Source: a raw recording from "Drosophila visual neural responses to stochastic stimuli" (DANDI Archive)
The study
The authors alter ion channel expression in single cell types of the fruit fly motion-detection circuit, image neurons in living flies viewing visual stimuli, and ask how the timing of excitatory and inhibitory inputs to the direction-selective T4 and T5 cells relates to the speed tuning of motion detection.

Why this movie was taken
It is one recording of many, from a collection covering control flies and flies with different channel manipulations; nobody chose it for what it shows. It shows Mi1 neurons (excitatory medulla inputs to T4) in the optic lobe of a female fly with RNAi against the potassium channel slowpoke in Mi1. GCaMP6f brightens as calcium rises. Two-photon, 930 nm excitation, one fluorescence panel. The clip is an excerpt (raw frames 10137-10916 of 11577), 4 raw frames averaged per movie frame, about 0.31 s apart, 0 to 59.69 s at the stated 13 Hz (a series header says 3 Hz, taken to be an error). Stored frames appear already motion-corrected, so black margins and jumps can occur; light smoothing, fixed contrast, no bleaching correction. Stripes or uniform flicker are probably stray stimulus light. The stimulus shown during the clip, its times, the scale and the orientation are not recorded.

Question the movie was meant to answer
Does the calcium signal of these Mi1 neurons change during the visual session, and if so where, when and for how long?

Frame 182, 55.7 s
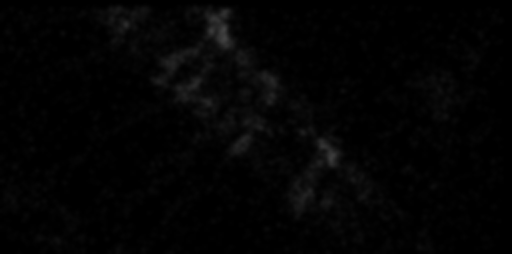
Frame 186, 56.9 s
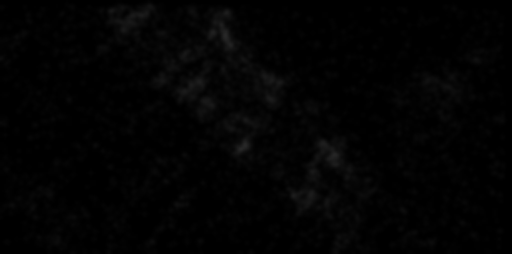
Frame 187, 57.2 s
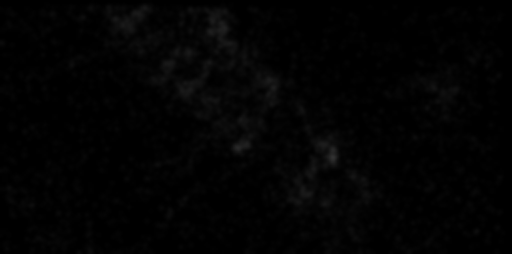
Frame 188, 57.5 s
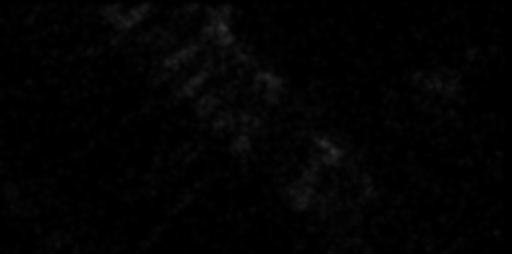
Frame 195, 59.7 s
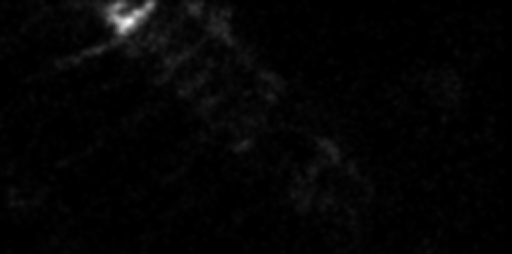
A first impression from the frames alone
One Mi1 column and its probable axon load calcium alone, about 3 s into the probably dark period. Frames show this arbor, faint through 58.5 s, doubling at 58.8 s and surging at 59.7 s above its level in the shared flash near 53.8 s. A thin process leaving it also brightens. The rest of the row stays at its lowest level and the stray light stays low. The same arbor gained little in the surges at 14.8, 34.2 and 44.3 s, so its strongest response comes when its neighbours are silent. Mi1 is columnar and ON, so a small bright feature in one receptive field is the simplest inference. A spontaneous event in a column with less BK channel is a more speculative alternative. The arbor lies at the strip edge, so lateral or depth movement bringing it into view is not excluded.

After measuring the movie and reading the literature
One visual column brightens while neighbours stay quiet
In a nearly dark stretch at the end of one clip, one spot in a row of fly visual neurons brightened strongly while almost all others stayed quiet, probably, though this could not be tested, because something bright appeared in its part of the visual field.

What the claim needs most, a stimulus log, does not exist here, and no other opened movie contains a similar dark epoch (0 of 5). The cause is therefore untested; what follows is one event in one fly.

The event is real in the pixels. Mi1 neurons repeat once per visual column and respond to light increments (established knowledge; also). After a shared flash, stray light drops and the row falls to its floor. About three seconds later an arbor at the strip's edge rises from about 10 to 21.8, 34.0, 28.5 and 87.3 grey levels in frames 192-195, passing its flash peak of 63.1; the thin process leaving it brightens too. Of 20 peaks along the row, 18 stay within 0.8-1.4x of baseline at frame 195. The row shifts by at most 0.6 px and the arbor was faintly visible before, so a registration jump is a poor explanation. A local depth shift cannot be measured, but seems unlikely.

Could processing have made it? Four-frame averaging, smoothing and fixed contrast cannot create a local ninefold rise, though averaging hides its time course. Excerpting matters more: the clip ends while the signal climbs, so peak, duration and any sequence of columns are unknown, and more than half the rise lies in the last frame. Cropping at the strip's edge shows only part of the arbor.

'Alone' is slightly too strong. An adjacent patch reaches 4.0x at frame 195, against little change at equal distance on the other side. It may be the next column or another part of this one.

My best reading is a local light, at about 0.75. It fits the arbor's weak part in earlier surges (correlation about 0.5) and full part in the flash, if the earlier stimulus missed its receptive field. The background also rises about 11% at frame 191 (p=0.004), but this support is modest: steps that large occur in 4.8% of lit-period windows, one far region shows none (p=0.24), a drift fits partly, and the background does not grow when the arbor jumps. A spontaneous event, perhaps favoured by reduced BK channel, stays at about 0.18. Column-restricted brightening also appears in a control fly and another slo RNAi fly under ordinary stray light, so nothing ties it to the knockdown.

The source paper could not be opened and the record does not mention the event. The nearest paper opened, PMC13211874, already describes Mi1 onset responses and localised receptive fields, which predict such an event given a local light. Only the unproven spontaneous reading would be new, so I score it low. Raw frames after 10916 and the stimulus log would decide it.

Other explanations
1. Spontaneous event in one Mi1 column, perhaps favoured by less BK channel (about 0.18). For: one column, dim screen, slo RNAi, weak stray-light evidence. Against: adjacent patch starting; no other column does this in the dark frames; column-restricted activity also in a control (under light). No dark-only control could be tested.
2. Motion, depth or motion-correction artefact at the strip edge (about 0.04). Against: shifts at most 0.6 px, arbor visible before, process rises too, 18 of 20 peaks unchanged. A purely axial, purely local shift is not directly measurable.
3. Stray light or detector artefact (about 0.01). Against: about 0.1 grey level in background versus about 77 in the arbor; background does not scale with the arbor.
4. Rebound after the flash without local light (about 0.02): onset is over 3 s after offset and local.

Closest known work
PMC13211874 (passages opened), nearest: Mi1 GCaMP6f responses to full-field flashes and spatiotemporal receptive fields from bar noise. Same cell and indicator; averages, C2 silencing rather than slo RNAi. Left as new: only one unexplained single-column event, which localised ON responses would already predict.
PMC6823504 (passages opened): same lab, about 13 Hz Mi1 imaging with ArcLight/iGluSnFR, full-field stochastic stimulus, stimulus bleed-through; no local event.
PMC7069908 (passages opened): review; Mi1 as band-pass T4 input; not this case.
PMC6079023 (not opened, abstract): Mi1 calcium imaging with inverse indicators and optogenetic L1 stimulation.

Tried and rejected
In-plane movement (rejected). Symmetric scatter halo for the neighbour (unlikely). Stray-light step as strong proof of a stimulus: downgraded after a check. Same dark epoch in five other movies: none. Other4 (eagDN) frames 150-151: shifts, margins, several bright columns, stray light unchanged, so not counted. Brief background dips at frames 4 and 8-9: arbor 11.5-13.3, no lone rise. Searches 22, 23, 28-30 gave no closer match.

